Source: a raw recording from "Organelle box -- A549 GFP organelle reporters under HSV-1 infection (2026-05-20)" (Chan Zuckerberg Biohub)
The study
Live human A549 lung adenocarcinoma cells, each well carrying one GFP-tagged organelle marker, were left uninfected or infected with mCherry-tagged herpes simplex virus 1 (HSV-1) at MOI 3 and imaged by spinning-disk confocal.

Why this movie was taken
It is one field of the uninfected control (well A3), a comparison for infected fields (well B3) with the same marker; it was not chosen for what it shows. Four panels show one field. Top left: LAMP1-GFP (lysosome marker), a maximum projection that may not span the cells' whole depth. Top right: label-free phase reconstructed from brightfield, one plane. Bottom left: the virus's mCherry channel, one plane; no virus was added to this well. Bottom right: Hoechst (DNA), one plane. There are 8 frames, every 3 h from 0 to 21 h, timed from virus addition to the infected wells; cells can move, divide or detach unseen between frames. Scale 0.349 µm per pixel. Contrast is fixed, with gamma 0.7 for fluorescence; the brightest parts can saturate. Bleaching, drift and focus are uncorrected. Fields of one well may overlap and are not independent replicates.

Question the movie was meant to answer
Without virus, do the LAMP1-GFP distribution and brightness, cell shape and coverage, and nuclei change over 21 h, and is there any signal in the mCherry channel?

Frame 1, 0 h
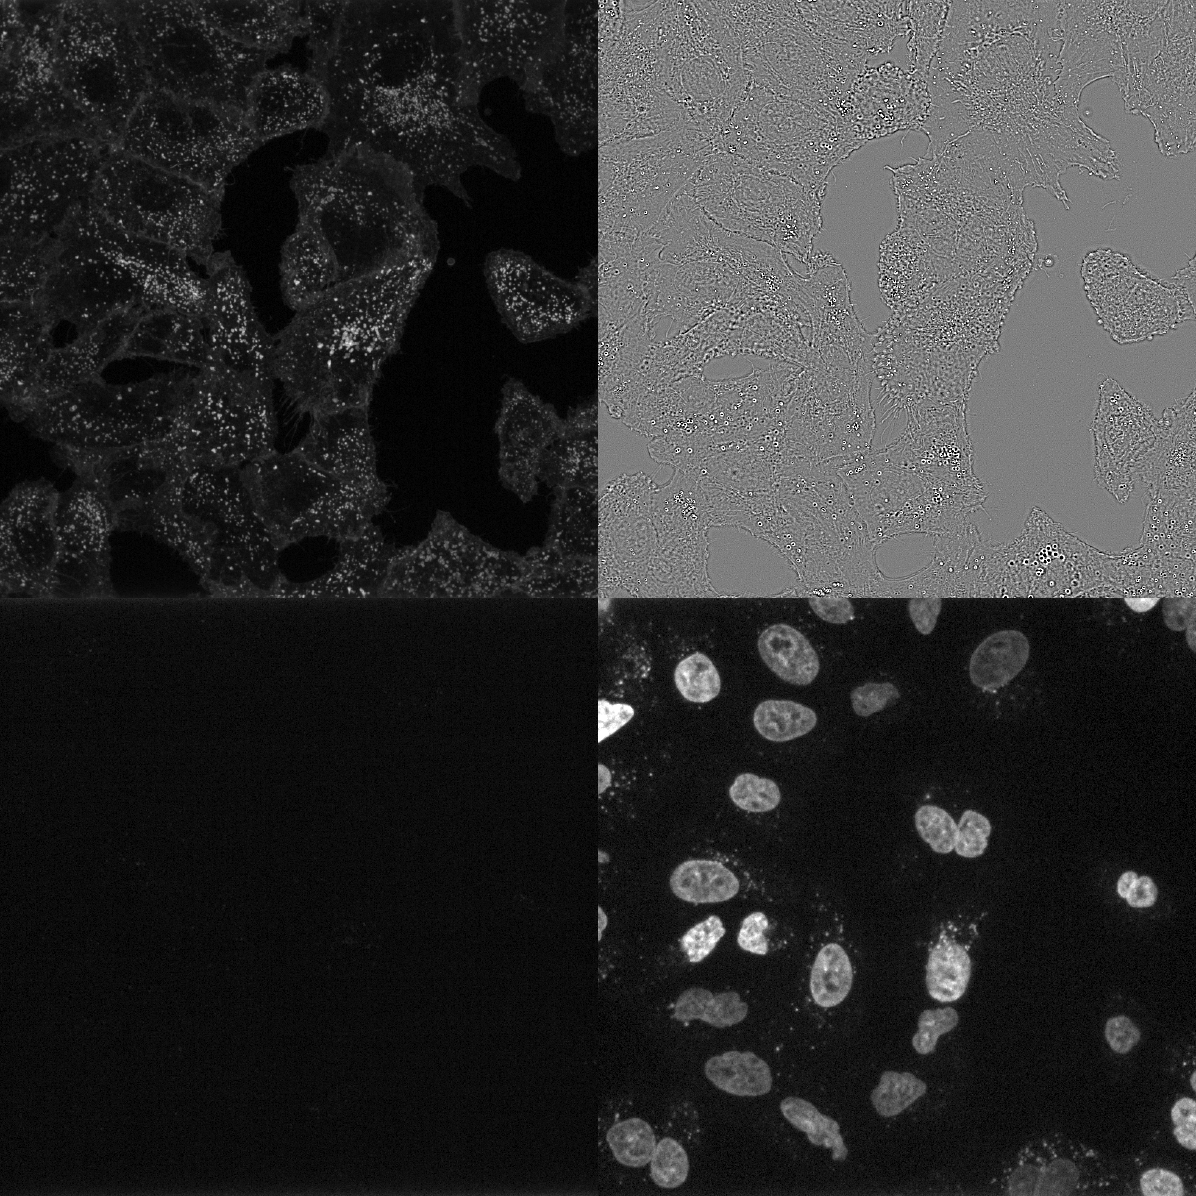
These A549 cells, an epithelial line from a lung adenocarcinoma, are growing as an unfinished monolayer, joined in a broad sheet with cell-free gaps and a few cells lying apart from it. LAMP1 is a heavily glycosylated protein of the late endosome and lysosome membrane, so LAMP1-GFP reports where these degradative organelles sit. Motors carry them along microtubules, dynein inward toward the nucleus and kinesins outward, with nutrient state shifting the balance. Here most cells hold scattered puncta, while several gather them into a dense cluster, probably around the microtubule-organising centre. A faint LAMP1 haze that outlines cell edges suggests some protein at the plasma membrane, as is known when LAMP1 is overexpressed.

The cells look healthy and adherent, with spread bodies and ruffled or spiky free margins. Nuclei are in interphase, with intact outlines and dark, probably nucleolar, areas; none shows mitotic chromosomes. Some are lobed or closely paired, which could mean recent division or binucleate cells, as expected in an aneuploid tumour line. Hoechst also marks small cytoplasmic specks beside some nuclei, possibly dye trapped in acidic lysosomes.

The mCherry channel shows no cell-associated signal, as expected without virus. This field sets the baseline for how lysosomes, cell cover and nuclei change by themselves over 21 h.

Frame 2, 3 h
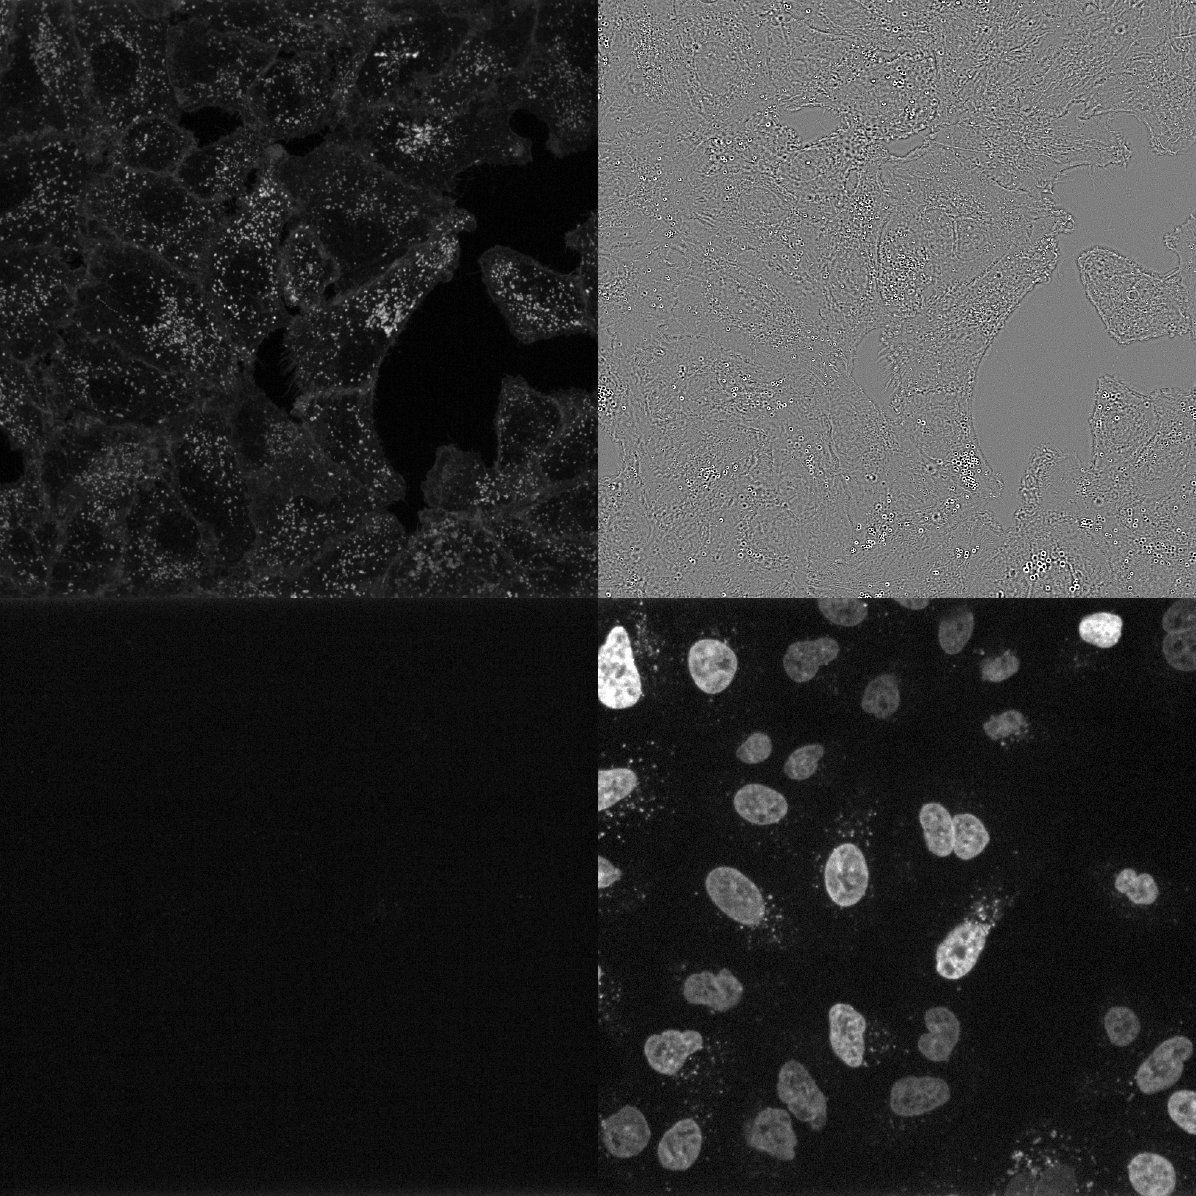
The uninfected sheet is closing its gaps, mainly because cells migrate and spread into free space. One cell, probably the same judging by its oval nucleus and its many LAMP1 puncta, has carried its nucleus about 36 µm into the crescent-shaped inner gap, leaving small openings, while the lower holes have filled. The broadest gap has only narrowed. Known drivers are actin-based protrusion at free edges and adhesion to neighbours.

Some cells probably divided unseen. Where one large nucleus lay beside a broad LAMP1 cluster, two smaller nuclei now lie close together, with two separate LAMP1 clusters nearby. That fits daughters sharing the parent's lysosomes, though no mitosis was caught and migration could bring two cells together. Another small pair in the sheet may have the same origin.

LAMP1 remains punctate and differs between cells, with no general loss or collapse. Several Hoechst speck groups overlap LAMP1 clusters, strengthening the trapped-dye reading. mCherry still shows no cell-associated signal.

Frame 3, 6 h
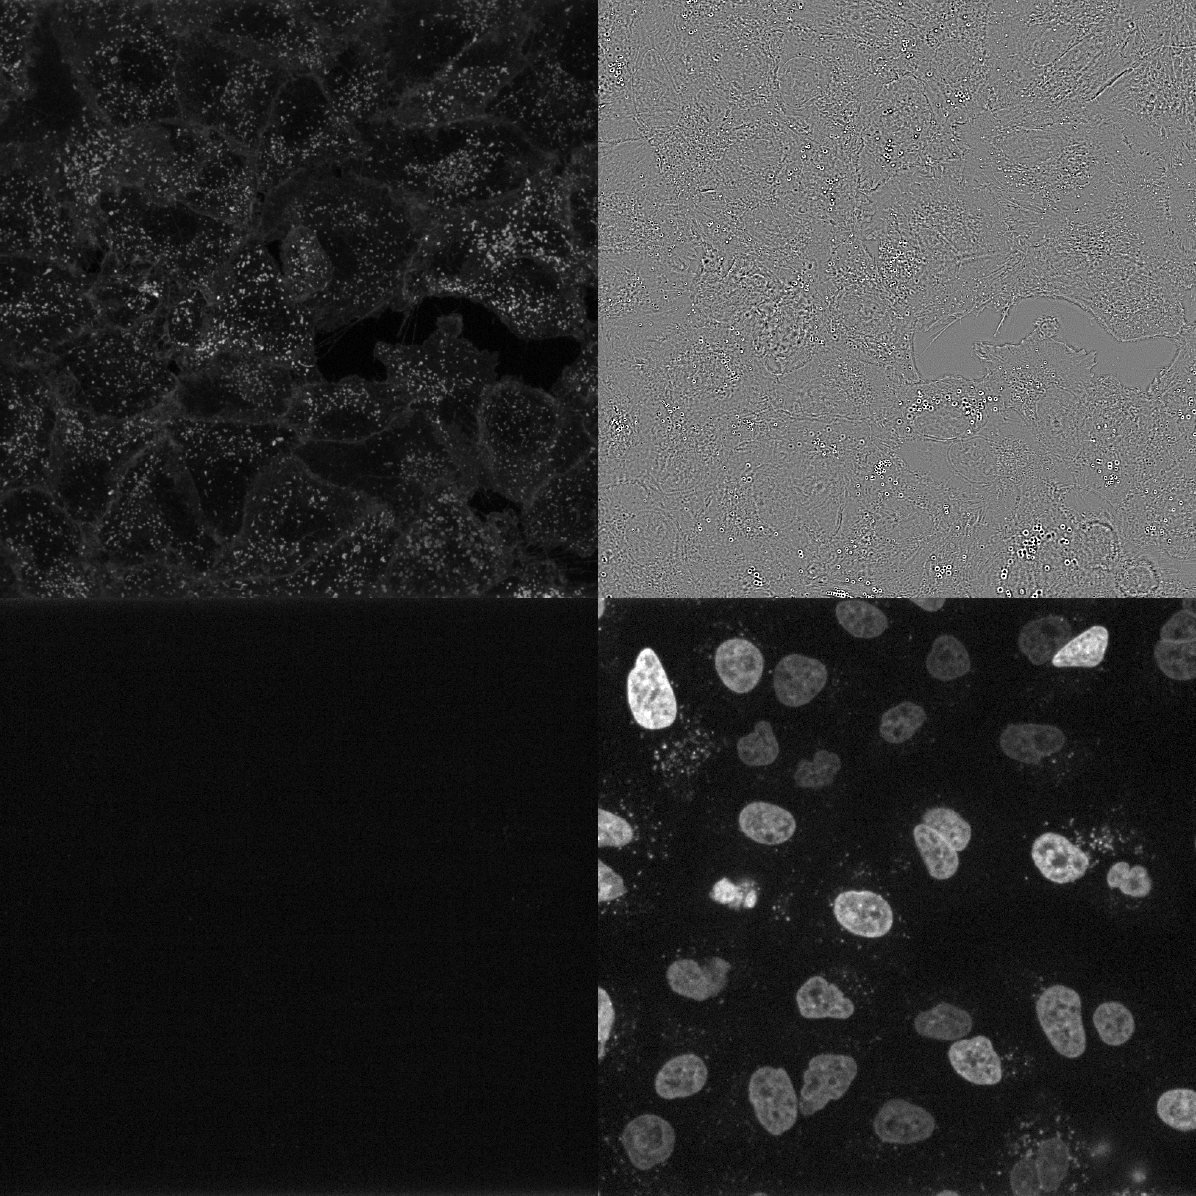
The uninfected cells are close to confluence: the broad gap is now a narrow opening. A second cell, different from the earlier migrant and previously at the rim of this gap, has advanced about 44 µm with its bright nucleus, Hoechst specks and LAMP1 cluster. It leaves space behind, crossed by fine strands that are probably retraction fibres, while a neighbour pushes a ruffled, probably actin-driven edge into the hole. The first migrant has moved back only about 15 µm.

The proposed daughter cells fit division better now. Their nuclei are larger, dimmer and farther apart, as expected when chromatin decondenses and cells respread, and their LAMP1 clusters have loosened into scattered puncta. The touching pair of nuclei in the sheet has turned but stayed together, favouring one binucleate cell.

Near the lower field margin, phase shows two rounded cells side by side, each over a blurred DNA mass, about 16 µm apart. They are probably sisters ending division above the Hoechst plane. Elsewhere, where an oval nucleus lay, chromatin is compact and very bright, in uneven clumps; this could be mitosis or apoptotic fragmentation. LAMP1 stays punctate overall, and mCherry still shows no cell-associated signal.

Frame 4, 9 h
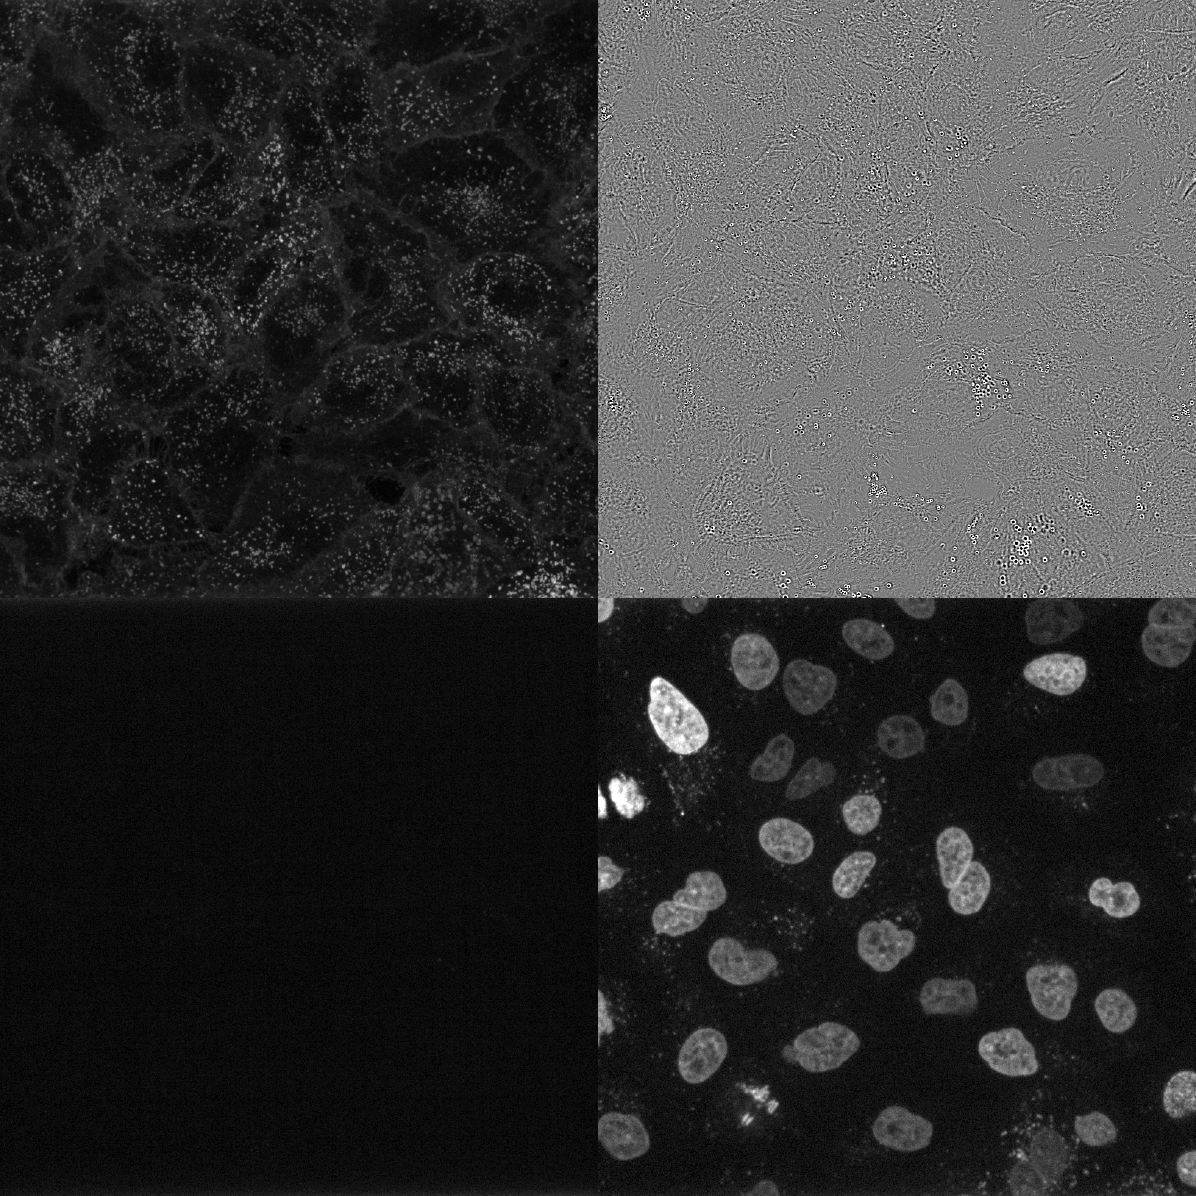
The uninfected cells are still proliferating as they become almost confluent. The narrow opening has closed, leaving only small gaps, so cells at its edges spread or moved across it. LAMP1 haze now traces mostly cell-cell borders where the free margin lay.

Two touching interphase nuclei now lie centred about 17 µm from where the bright clumped chromatin was. That favours mitosis over apoptosis at 6 h, though whether these daughters have completed cytokinesis is unclear. Farther into the sheet, two small nuclei have probably replaced the first migrant's large oval nucleus, each about half its area and Hoechst signal, so that cell probably divided after migrating. At the field's margin, two compact, ragged chromatin masses lie side by side, probably separating in anaphase. Low in the sheet, one nucleus has given way to scattered bright rods and clumps, suggesting prometaphase or disordered mitosis; fragmentation in a dying cell remains possible. The two rounded cells seen near the lower margin at 6 h have flattened or left.

The second migrant can no longer be identified confidently. LAMP1 remains punctate, clustered in some cells and scattered in others, and mCherry shows no cell-associated signal.

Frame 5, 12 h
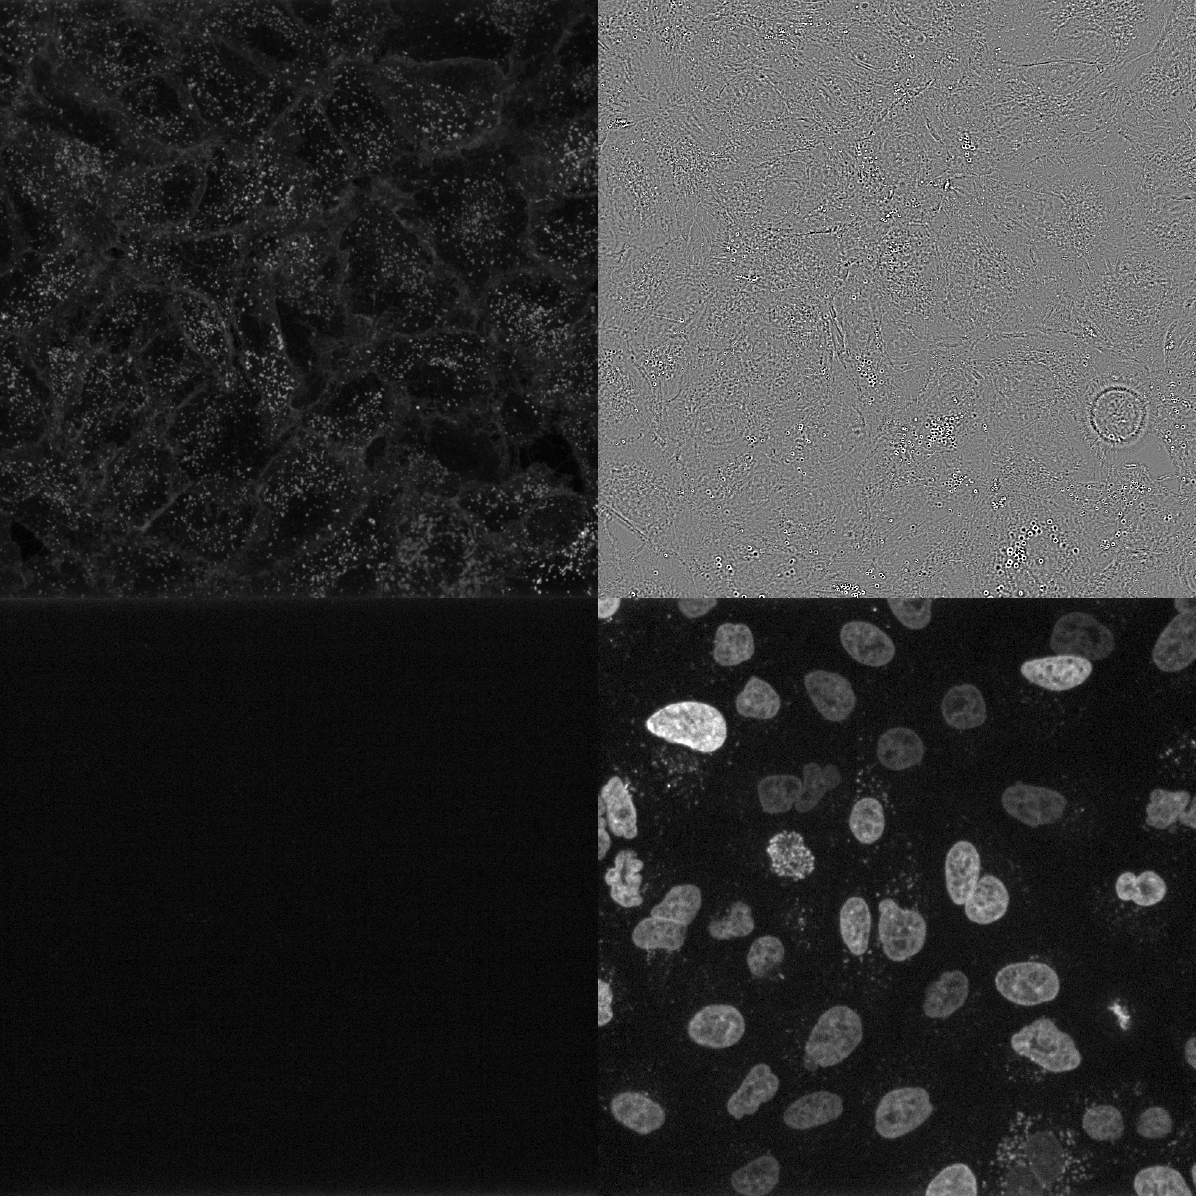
The uninfected cells keep dividing although the sheet is almost closed, so nearly full cover has not yet stopped proliferation. One cell is in mitosis: it has rounded up, as the phase image shows, around a compact chromatin bar, probably a metaphase plate seen edge-on. Rounding, known to depend on cortical actomyosin tension and loosened adhesion, may explain the LAMP1-poor opening beside it. Deeper in the sheet, a formerly smooth oval nucleus has condensed its chromatin into granules while keeping a rounded outline, fitting prophase.

Two nuclei now lie where the scattered chromatin rods were, favouring mitosis over cell death at 9 h. Two small pairs have also replaced single nuclei elsewhere, probably divisions completed between frames.

LAMP1 remains punctate, with borders still faintly outlined and no general loss. The rounded cell's dim LAMP1 is hard to judge, because the projection may miss its height. mCherry still shows no cell-associated signal.

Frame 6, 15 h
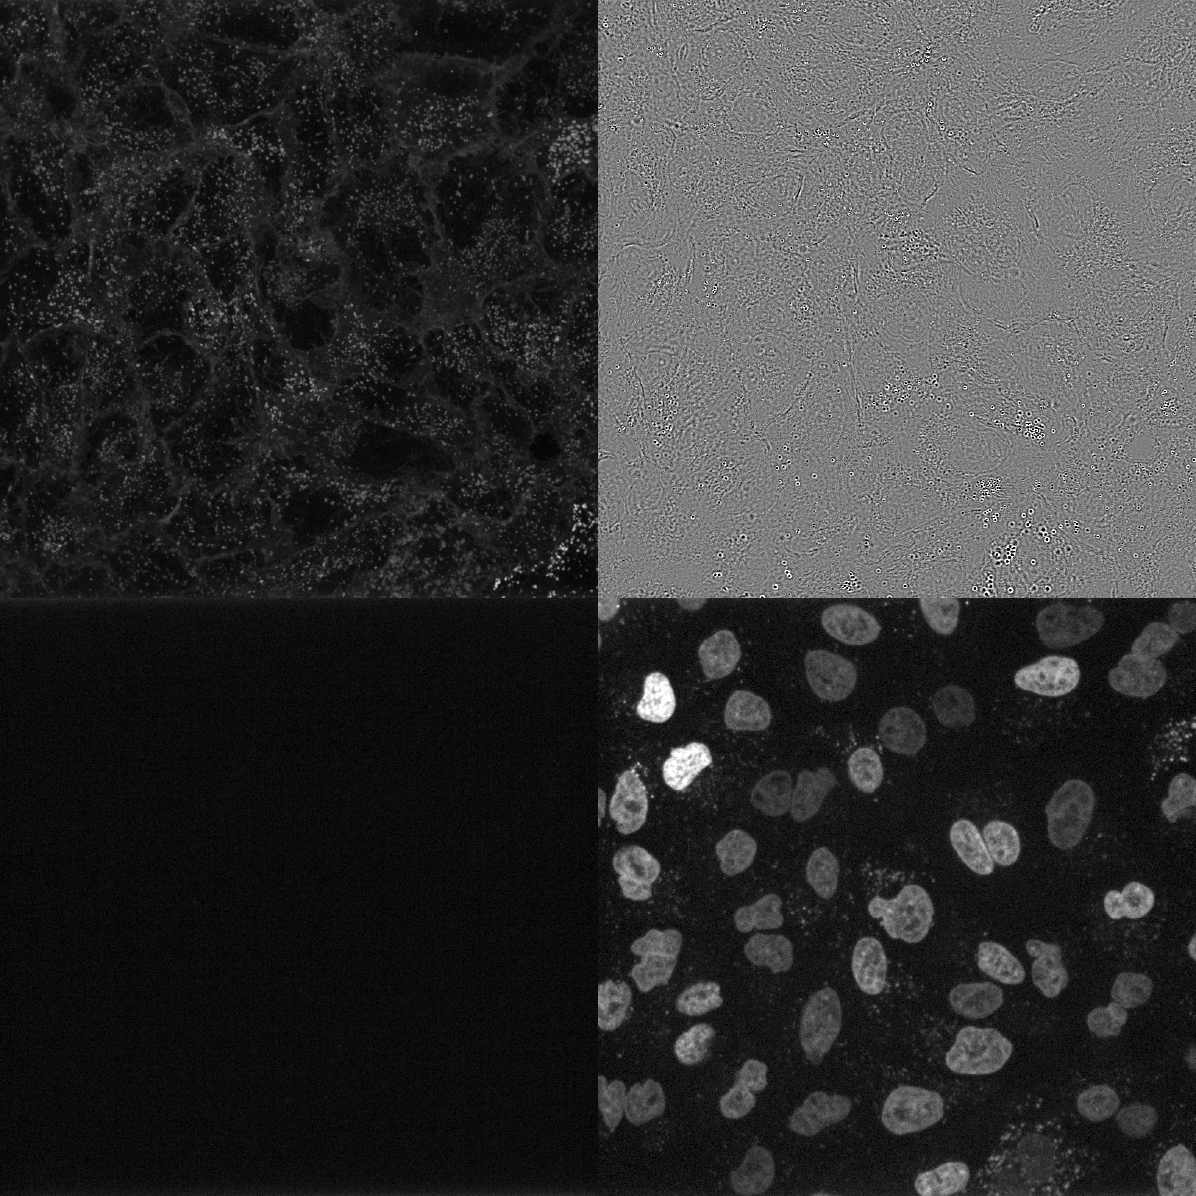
Mitoses under way at 12 h have finished, so the uninfected cells are still multiplying under nearly full cover. Two nuclei now lie about 31 µm apart on either side of the prophase position, fitting daughters that have already respread. The rounded metaphase cell has flattened, and two small interphase nuclei lie touching where its plate was. The very bright nucleus and two other oval ones have each been replaced by a pair, probably divisions completed unseen. Both daughters of the bright nucleus remain bright, so that staining may reflect unusually high dye retention or DNA content in this lineage. No mitotic figure is visible now, but one frame cannot show that division is slowing.

The two nuclei left by the clumped chromatin of 6 h still touch, and LAMP1 outlines them together with no border between them, so cytokinesis may have failed.

The lower marginal gap has filled, and the opening beside the former metaphase cell has shrunk to a small round hole, probably as the daughters and neighbours respread. LAMP1 remains punctate with faint borders and no general loss; mCherry still shows no cell-associated signal.

